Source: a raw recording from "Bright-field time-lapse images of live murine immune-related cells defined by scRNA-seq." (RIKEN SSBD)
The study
The depositors filmed single live mouse cells, isolated each with an automated cell picker and gave it a type by single-cell RNA sequencing. One set covers three cell lines (T cell, leukemia, hematopoietic progenitor), the other primary blood mononuclear cells.

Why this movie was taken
It is one of many recordings pairing a cell's label-free appearance with its sequenced type; it was not chosen for any event. This cell was typed as T cell line; the three lines were probably imaged as a mixture (inferred from the file name). Single panel, greyscale transmitted light, one focal plane, Nikon Ti2-E, 20x objective. There is no reporter: brightness is optical contrast and depends on focus. 30 frames, 1 min apart, 0 to 29 min. The field is a 32 x 32 µm crop, enlarged 4x (bicubic) to 0.08 µm per pixel, so fine detail is limited; contrast is fixed, with no frames dropped or averaged. The crop appears re-centred on the cell each frame (inferred), so travel cannot be read and other objects may shift. Any other cell in view is of unknown type. No treatment or control is recorded; medium, temperature and substrate are unknown.

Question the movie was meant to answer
What do the outline, size and internal texture of this cell look like over 29 min, and do they change?

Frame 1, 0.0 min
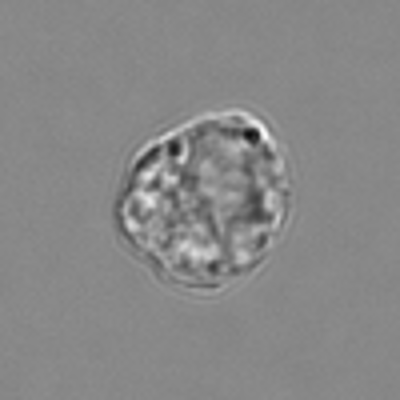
This is a single mouse cell from a T cell line, alone in the field, with no partner cell or known stimulus acting on it. In T cells generally, a contractile actin-myosin cortex under the plasma membrane sets the shape. Resting cells stay round, while migrating ones polarise, with an actin-rich front and a trailing uropod. Without a label, contrast comes from refractive index and focus, so organelles can be inferred but not identified. The recording asks how stable the outline, size and internal texture are over half an hour.

At the start the cell is compact and unpolarised, with no clear leading edge or uropod. It is about 14 by 12.5 µm, large beside a resting blood T cell (roughly 6–8 µm) but plausible for a proliferating line. Its outline is bluntly angular, with a flattened upper-left side, so cortical tension is probably not uniform. A smoother region right of centre is probably the nucleus; coarse, granular cytoplasm lies mainly to its left and below, likely mitochondria and vesicles. Two compact, high-contrast bodies near the upper margin could be lipid droplets or lysosomes. The continuous border and lack of large blebs suggest an intact cell, though one frame cannot establish viability.

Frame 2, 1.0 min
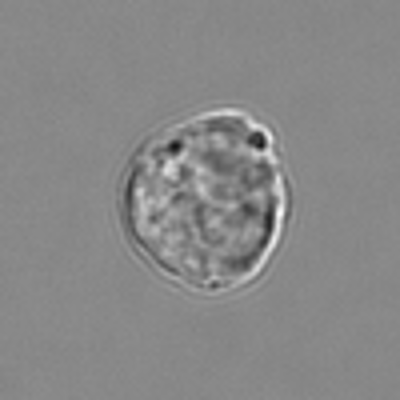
The cell's cortex is active on a scale of a minute: the cell rounds along its left side while pushing out a small local bulge at its upper-right edge. The bulge is roughly 2 µm across, set off by a shallow notch, and holds one of the two compact bodies, which lay under a smooth border before. A weak spot in the actin cortex, or its detachment from the membrane, could let internal pressure push out such a bulge, as in blebbing. A small actin-driven ruffle, or a granule pressed against the membrane, would look similar.

Overall size barely changes, which argues against marked swelling or shrinkage. The coarse granules on the left and below lose contrast, and the smooth area I called the probable nucleus is no longer distinct, so that identification is weaker. Organelles may have moved, but the rim contrast changed too, so slight rolling or a focus shift could explain much of this. The cell remains unpolarised.

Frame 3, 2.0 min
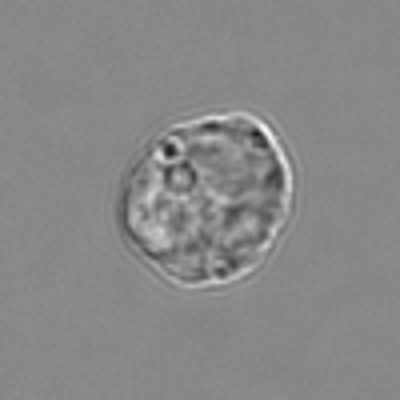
The bulge has been absorbed within a minute: the cortex beside the compact body now runs as one smooth, slightly fuller curve, with the notch gone. Blebs in other cells typically retract as actin and myosin reassemble beneath the membrane, and that may have happened here. However, the neighbouring border moved outward to meet the bulge, so broader cortical relaxation or a ruffle spreading sideways fits as well. The compact body stays just under the membrane, so it was not shed.

The cell becomes a little shorter and slightly wider, which suggests redistribution of contents rather than a volume change. A ring-like structure about 2.5 µm across now shows beside the other compact body, probably a vacuole or large endosome. It may only have come into focus, since that body also gained a halo. A smooth region reappears in the upper half, again compatible with the nucleus, with granular cytoplasm below and to its left. No front or uropod has formed.

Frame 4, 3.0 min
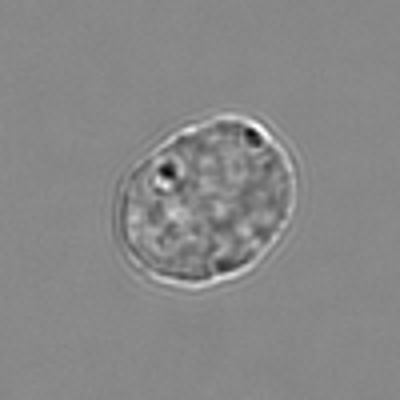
The cell lengthens into a smooth oval, its most elongated shape so far, so its cortex is still remodelling without committing to a polarity. The upper-left side draws flatter while the lower-left side fills out, leaving the cell about 14.5 by 11.5 µm, longest between its lower-left and upper-right ends. The projected area stays similar, so contents were probably redistributed under uneven cortical tension, though a slight roll of a non-spherical cell would look much the same. The border is continuous, with no bleb, front or uropod.

The upper-left compact body now sits about 1 µm deeper from the nearest border, which could reflect cytoplasmic flow, transport or rolling. The ring beside it is no longer visible, and a small bright spot lies there instead. A vacuole might have moved or collapsed, but loss of focus is at least as likely, because the whole interior turned finely mottled at the same time. The smooth area has also lost its boundary, so I still cannot place the nucleus confidently.

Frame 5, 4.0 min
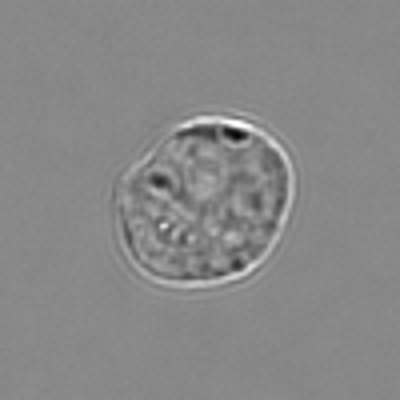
The cell's contents shift together around its periphery while the cortex reshapes. The two compact bodies and a dark patch near the lower margin all move the same way, each by roughly 1–1.5 µm or 10–15° counterclockwise. Such matched motion favours the whole cell turning, or a coherent flow of cortex and cytoplasm, over separate organelle transport.

The upper margin swells into a broad, low bulge, leaving a shallow indentation beside the left compact body. Turning of an irregular cell could shift the flattened side, but the new indentation suggests local deformation too, probably from uneven actomyosin tension. A dark crescent beneath the bulge might be granule-poor cytoplasm, as in a broad bleb, or simply edge optics.

Projected area changes little. A pale, rounded region about 3–4 µm across appears in the upper half, perhaps a vacuole or part of the nucleus. Sharper bright granules at the lower left suggest a different focal level. The cell still shows no clear front or uropod.

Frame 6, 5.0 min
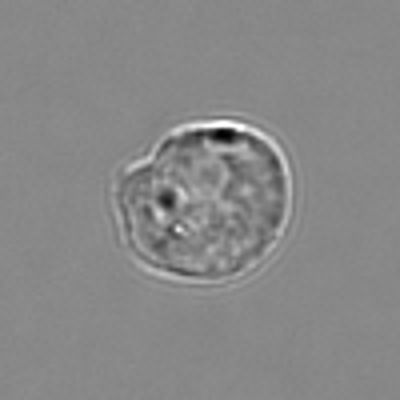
The cell's cortex pinches in on the upper left. The shallow indentation becomes a sharp notch that sets off a low lobe, about 2–3 µm wide, along the left side. This is the strongest local deformation so far, and probably reflects a contracted band of actomyosin beside a weaker, yielding stretch of cortex. The lobe is fairly free of large granules and has a double contour along its outer edge. That would fit a bleb lifting off the underlying cortex, but also a thin ruffle or an edge lying at another height.

The contents keep turning counterclockwise, but unevenly: the left body moves furthest, about 1.7 µm, and also goes deeper, the brightest granule moves a little over 1 µm, and the right body only about 0.8 µm along the margin. The notch stays almost in place, so rigid rolling cannot explain everything; internal flow or local contraction must contribute.  The dark lower patch is no longer distinct, perhaps through defocus.

The pale upper region persists with a partly curved border, compatible with the nucleus. Overall size changes little. The cell is now asymmetric, but one lobe does not establish migratory polarity.

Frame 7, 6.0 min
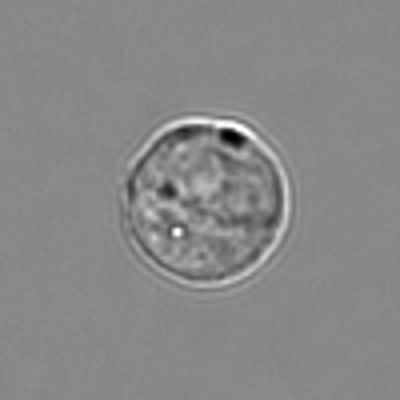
The cell takes its left lobe back within a minute and becomes nearly round, about 13–13.5 µm across, so the deformation was a reversible cortical excursion and not the start of migratory polarity. The notch and the double contour at the lobe's edge are gone, leaving a flatter stretch of border. Projected area stays similar, so its contents were probably drawn back in without obvious loss of material. Retraction of a bleb by rebuilt actomyosin fits this speed, as does relaxation of the contracted band at the notch.

The counterclockwise drift ends and partly reverses. Both compact bodies shift slightly clockwise, by roughly 0.7 µm, while the bright granule barely moves. This weakens steady rolling as an explanation and favours contents being displaced as the cortex deforms and recovers.

The granule becomes round and sharp as the left body fades, probably because their heights relative to focus changed. The pale upper region persists, and a dark band now appears to its lower right, but neither yet defines the nucleus.

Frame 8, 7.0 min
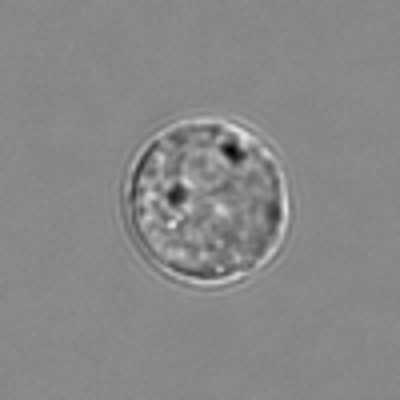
The cell holds its recovered round form, about 13 µm across. The flatter left stretch fills out, so cortical tension is probably more even than during the lobe. No bleb, front or uropod is visible, and the projected area barely changes.

The contents keep rearranging inside this steadier outline. The right compact body shifts about 1.2 µm inward, leaving a narrow gap beneath the membrane, while the left body moves about 0.8 µm toward the centre. The bright granule shifts the opposite way, so the two bodies and the granule come closer together. A flat, in-plane rotation cannot do this. Tilting of the cell out of the plane could, by carrying a body over the curved surface without detaching it from the cortex; cytoplasmic flow is an alternative.

The granule loses its sharp round form and the rim weakens, so focal height has probably changed too. Coarse texture now lies mainly to the left and below, with a smoother right side. That modestly revives the original nuclear placement, though no nuclear border is visible.

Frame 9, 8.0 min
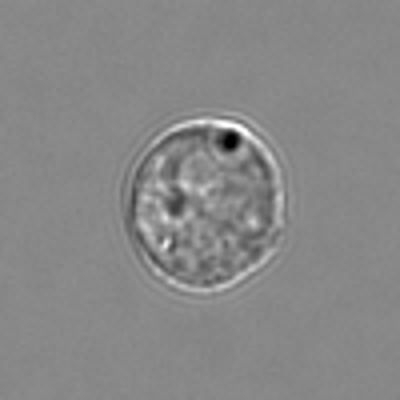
The cell's cortex becomes uneven again. The round form of the last two minutes gives way to a slightly longer one, about 14 by 12.5 µm, with a flattened lower-right side ending in a blunt shoulder. The rim is weak at that shoulder, and a dark line runs just inside it. This could be the base of a low bleb or a small fold, though an edge at another height would look similar. Projected area changes little, and no front or uropod forms.

The inward convergence of the contents reverses, and they turn counterclockwise together. The right compact body returns almost to the membrane and looks round and dark, while the bright granule moves about 1.6 µm the opposite way. Their spacing grows far more than the outline lengthens, so stretching alone cannot explain it, and tilting back or internal flow probably contributes. Both bodies, the granule and the finer texture also share a turn of roughly 5–15°, which fits movement of the cell or its contents as a whole better than separate transport. The quick return gives little support for lasting inward transport of the right body.

The pale upper region now has a clearer rounded border, about 3 µm across, which seems small for a whole nucleus and favours a vacuole or part of the nucleus.

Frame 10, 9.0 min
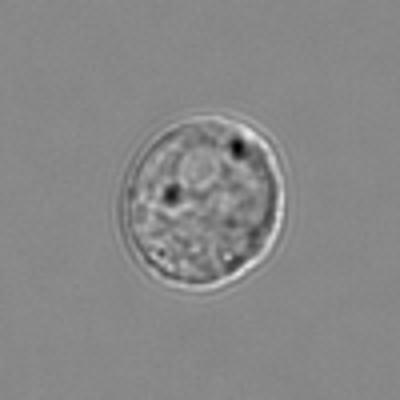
The cell's two compact bodies slip clockwise against contents that hardly turn. The bodies shift by about 0.7–1 µm, or roughly 7–16°, partly undoing the counterclockwise drift seen earlier. The pale round region moves only about 0.3 µm, with no clear turn, and the finer texture around it stays almost in place. Rigid turning of the cell in the plane therefore fits poorly. A small tilt, which moves structures at different heights by different amounts, sliding of the cortex over the interior, or separate transport all remain open. The bright granule at the lower left does not clearly follow the bodies either: a small dark spot now lies slightly nearer the border, but a focus shift makes its identity uncertain.

The cortex smooths out at the lower-right shoulder, where the border is now continuous and the inner dark line is gone, though the side stays somewhat flat. Projected area changes little, and no front or uropod forms.

The pale region now shows a nearly complete circular contour, still about 3 µm across. A vacuole remains possible, but a nucleolus inside a larger, poorly outlined nucleus is another candidate.

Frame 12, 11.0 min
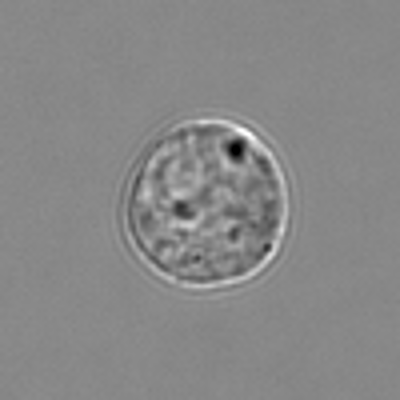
The cell's contents swing counterclockwise, and this time most of them take part. The pale region moves by about 1.5 µm, and the lower granules shift toward the right side by about 3 µm if I have followed them correctly through their bright-to-dark focus changes. The left compact body moves about 1.6 µm in the first minute, then drifts slightly back, ending close to where it lay before its clockwise slip. Most of these structures turn by roughly 25–35°, but the right body dips inward and returns almost to its starting place.

A flat, rigid spin cannot leave that body behind. The cell may be rolling about a tilted axis near it, or cytoplasm may flow past a body held at the cortex. The repeated reversals of the bodies suggest fluctuating cortical forces or passive rocking, not sustained streaming.

The flat lower-right side rounds out by 10 minutes, with little area change and no bleb, front or uropod. The pale region loses its clean circular contour, so its identity stays open.

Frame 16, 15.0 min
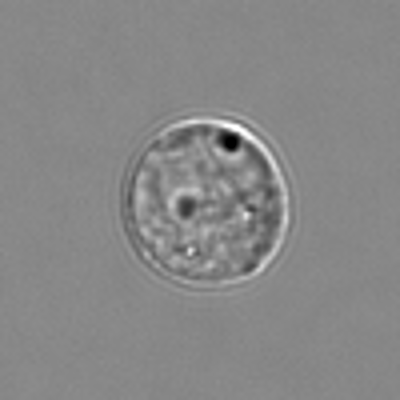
The cell's compact body and granule on the left rock out and back while its outline stays stable, which argues against sustained streaming. By 12 minutes the left compact body swings about 1.8 µm clockwise toward the border, and a bright granule below shifts the same way a minute later. The pale region moves only about 0.5 µm as the body swings, so this is not one rigid turn in the plane. The body and granule then nearly pause, before moving together by about 1.7 µm in the last minute, back toward the cell's middle and right. The left body ends within about 0.5 µm of its 11-minute position. The right body moves less than 1 µm and ends against the membrane, so a tilted roll, or flow past a cortex-held organelle, still fits.

The pale region regains its 3 µm circular contour at 12–13 minutes, then fades again. It is probably one persistent structure passing through focus, either a vacuole or a nucleolus. The granule briefly looks double, so it may be two vesicles.

The cell remains about 13 µm across. Brief interruptions in the lower-right border at 12–13 minutes smooth over, suggesting small folds or uneven edge height, and no front or uropod forms.

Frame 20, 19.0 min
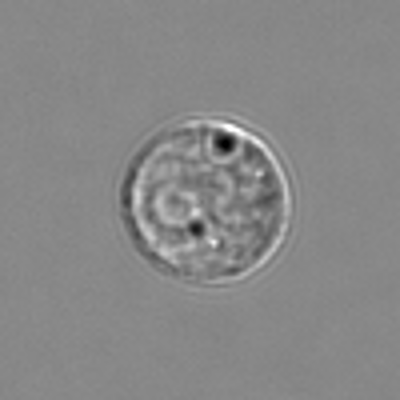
The cell's left-side contents turn further counterclockwise while its outline stays nearly round and about 13 µm across. The left compact body travels unevenly. At 17 minutes it steps back clockwise by about 0.8 µm, as the right body does by a similar amount while dipping inward, and its largest forward step, about 1.3 µm, follows by 18 minutes. It ends about 1.9 µm past its 15-minute position, so the rocking does not always return to one resting orientation.

The pale region shows its circular contour from 16 minutes, about 3 µm across, and between 17 and 18 minutes shifts by nearly the same amount and direction as the left body. That favours both being carried by one turning mass. Vacuole or nucleolus remains undecided. The right body returns to the margin after its dip, so a tilted roll or a cortex-held organelle still fits. It looks elongated at 16 and 18 minutes, perhaps because it is two adjoining granules.

By 19 minutes a dark crescent borders the left rim. This could be a low, granule-poor cortical lift or just edge height. No front or uropod forms. Another cell edges into view only at 17 minutes, without contact. Since the view stays centred on this cell, the two shift relative to each other within a minute, as loosely attached cells would.

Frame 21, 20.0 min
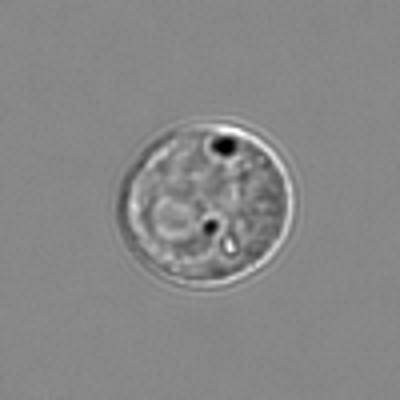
The cell's lower contents swing further counterclockwise, extending the turn of the past few minutes. The left compact body and the bright granule beside it travel together, about 1.2 µm toward the right side, so they probably share the same moving cytoplasm. The pale circular region follows the same turning sense but moves less, about 0.8 µm, and its gap to the compact body widens by roughly 0.6 µm. This weakens my suggestion that both are carried by one rigid mass in the focal plane. A tilted roll or uneven cytoplasmic flow could explain it, particularly since the right compact body stays almost fixed at the membrane.

The right body again looks elongated and the granule has become oblong, compatible with adjoining vesicles, though reorientation or focus could do the same. The cortex flattens slightly along the upper left, making the cell a little wider than tall with little area change. The dark left crescent persists, but still cannot be told from edge height. No front or uropod forms.

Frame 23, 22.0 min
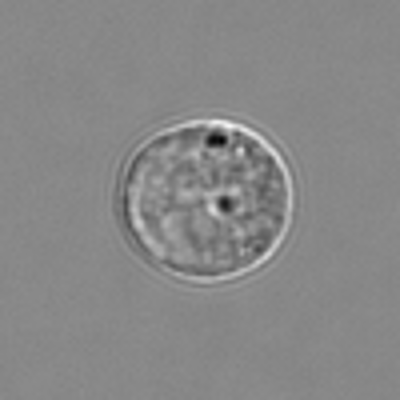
The cell's contents keep turning counterclockwise, but unevenly. The left compact body moves about 1.5 µm in the first minute and 0.9 µm in the second, ending close to the cell's middle. By 21 minutes the bright granule is still close by; a minute later the best match is a speckled cluster near the lower-right border, so the two have probably separated. Tilting would spread apart structures at different heights, as would uneven cytoplasmic flow.

The right body stays nearly still, then shifts about 0.8 µm along the membrane by 22 minutes, together with a small granule beside it. Strict cortical anchoring therefore looks less likely, unless the cortex moves too. The body now looks two-lobed, which strengthens the case for two adjoining granules.

The pale region loses its circular contour. The dark left crescent thins to a narrow rim without a notch, compatible with a cortical lift settling or a change in edge height. The cell flattens briefly to about 13 by 12 µm, then rounds up again, without a front or uropod.

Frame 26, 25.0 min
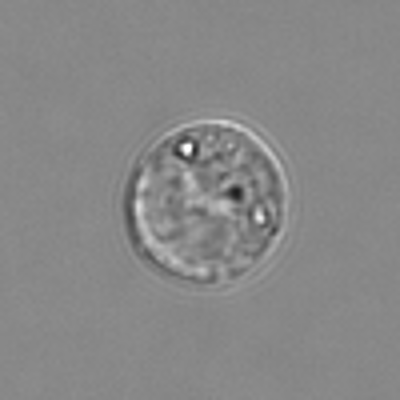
The cell's contents turn counterclockwise again, mostly in the last minute. Until 24 minutes the central compact body and the lower-right cluster shift only slightly. The body then moves about 2 µm and the cluster about 2.6 µm, side by side up the right half of the cell. The right body loses its solid dark look by 23 minutes and at 24 appears as a speckle beside a dark smudge; its best match at 25 minutes is a bright-centred sphere about 2.4 µm along the upper margin from its 22-minute place. If that match holds, the body is not anchored to a fixed cortex, which I had considered because it lagged. Whole-cell turning, or a cortex flowing with its cytoplasm, fits better, although in the last minute the angles range from about 20° for that body to about 50° for the central one.

The body and the cluster both switch to bright centres, so tilt or focus has changed too. At 24 minutes curved internal contours about 5–6 µm across appear in the lower half, then fade; they could be nuclear folds or vacuoles.

The cortex flattens briefly at lower right by 23 minutes, then rounds up near 13 µm. The dark left crescent broadens again, without a front or uropod.

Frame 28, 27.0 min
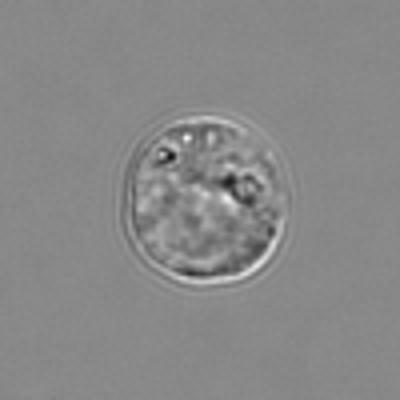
The cell's contents keep turning counterclockwise, but in sequence more than as a unit. The right compact body, if I have followed it correctly to the upper-left margin, moves about 1.8 µm in the first minute and a small granule behind it about 1.7 µm, both turning by close to 18°. In the second minute these two hold their angle while the cluster swings about 25° and the central body about 15°. Over the two minutes the upper structures turn by roughly 17° and the cluster by 35–40°. A rigid spin in the plane cannot give such staggered timing, so tilting or internal shear must contribute. In mouse embryonic stem cells, the nucleus and nearby organelles can spin together [PMC6922317]; that is a further candidate, but the nucleus is not identified here.

The cluster closes on the central body, and by 27 minutes looks like a speckled ring about 2 µm across, perhaps vesicles around a vacuole, though focus has changed too. A mottled, rounded area below it is a tentative nuclear candidate.

The dark left crescent gives way to a bright rim by 26 minutes, favouring changing edge height over a cortical lift. The left side then flattens and the upper-right border fades, without a front or uropod.

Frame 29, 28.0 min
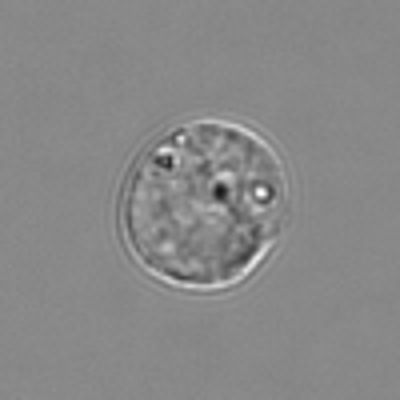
The cell's counterclockwise turn largely stops, and its contents now spread apart. The compact body at the upper-left margin barely moves, and the small granule beside it advances only about 0.6 µm counterclockwise. The central body shifts about 1 µm toward the cell's middle while the best match for the cluster moves about 1.3 µm toward the right border, so their gap roughly doubles to 3.4 µm. In-plane turning cannot do this; tilting of structures at different depths, or internal shear, could. The cluster now looks like one bright-centred sphere, so its speckled ring was probably partly a focus effect, and a single large vesicle or lipid droplet becomes more likely.

The cortex rounds out on the left but straightens at the lower right, where the bright rim ends abruptly at a blunt corner below a faint-edged stretch. As at 8 minutes, a low bleb, a fold or uneven edge height could explain it. The rounded nuclear candidate loses distinctness. Size stays near 13 µm, without a clear front or uropod.

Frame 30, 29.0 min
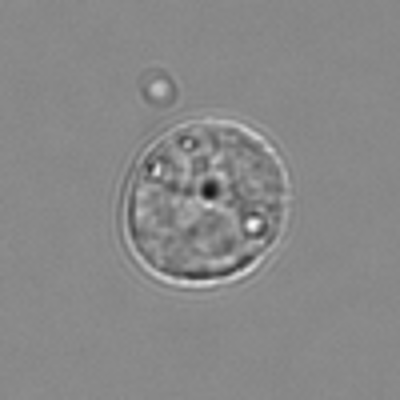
The cell's contents keep spreading apart, so the mostly counterclockwise turning of the 25–27 minute frames gives way to mixed motion. The bright-centred sphere swings clockwise by about 2.6 µm, while the upper-left body moves about 1 µm counterclockwise and its neighbouring granule about 0.7 µm the other way. The central body shifts about 0.9 µm leftward. A tilting roll carrying structures at different depths, or internal shear, could do this. Both upper structures also change contrast, which supports a height change.

The cortex closes the abrupt lower-right corner into a continuous border, though that side stays flattish. A low bleb or fold may have settled, or the edge returned to focus. A 3 µm body appears outside, separated by a narrow gap. All tracked granules remain inside, so debris, a vesicle or a defocused small cell drifting in is likelier than shedding.

Over 29 minutes, the cell stayed near 13 µm and unpolarised, with brief cortical deformations and continually rearranging contents. The nucleus remains unidentified.

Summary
This T cell line cell keeps its form through a balance that is well known in lymphocytes: a contractile actin-myosin cortex resists internal pressure, and local imbalance deforms the surface. The cortex is most visibly active early. A 2 µm bulge appears at 1 minute and is absorbed by 2. The cell lengthens to about 14.5 by 11.5 µm at 3 minutes, forms a notch and left lobe at 4–5, and is round by 6. The bulge and lobe resemble bleb extension and retraction, which takes 1–2 minutes in other cells [PMC4632591], though a ruffle remains possible. From then on the cell stays near-round, with only minor flattening or border irregularities, notably at 8 and 28 minutes. Its contents never settle. Compact bodies and granules shift counterclockwise at 4–5 minutes and again at 8. The two bodies slip clockwise at 6 and 9, the second time with little turn of the surrounding contents. The left body and a granule rock until 15, after which the contents turn mostly counterclockwise, most strongly at 24–25 minutes and then in a staggered way, before spreading apart at 28–29. Rolling about a tilted axis, possibly passive, or cortical and cytoplasmic flow could carry them. The cell forms no sustained front or uropod, and neither division nor fragmentation is seen.

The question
The movie answers this partly. Outline is the clearest: it is bluntly angular at 0 minutes, elongated at 3, lobed at 5, and nearly round at 6 and from about 10 on, with slight flattening that comes and goes, so shape changes are brief and reversible, with a drift toward roundness. Size is fairly clear: the cell stays about 13–14 µm across. Changes in projected area after the first minutes are about 5% and within the uncertainty of focus and orientation. Texture is unclear. Interior contrast falls by about a third over the first four minutes, as coarse granularity gives way to finer mottling with discrete granules, then partly recovers and fluctuates; several granules have bright centres by 29. Because rim contrast and granule polarity also change, focus and tilt cannot be separated from real reorganisation. No nucleus can be identified.

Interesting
1. The larger cortical deformations are confined to the first minutes. The cell may have been recovering from handling or settling, or may bleb in bursts; confidence is low. Of three other recordings of this line, one cell deforms throughout, one is most elongated in its first minutes and then rounds up, and one is nearly round from the start, so early deformation is not a shared settling response. Longer recordings with an F-actin and membrane reporter, varied settling times and mild myosin inhibition would test this.

2. The contents turn unevenly, reverse, and lean counterclockwise late on. I am confident that they move, but not about the mechanism: rolling carries cortex and interior together, whereas flow shears them. In mouse embryonic stem cells the nucleus and nearby organelles spin together at up to 13° per minute, almost always in one direction [PMC6922317]; the reversals and larger minute-to-minute steps here fit that less well. Another cell of this line rocks by up to about 10° both ways with no net turn, so some rocking may be ordinary for loosely held cells. Fast three-dimensional imaging with surface beads and labelled organelles would separate these, and loosely tethered or fixed cells would reveal passive rocking.

3. A pale, 3 µm circular region recurs at 8–9, 12–13 and 16–20 minutes and often, though not always, moves with nearby contents. It is probably one structure passing through focus, either a vacuole or a nucleolus; confidence in its identity is low. Focal stacks with DNA, nucleolar and endolysosomal dyes would identify it, and a lipid dye would test the compact bodies.

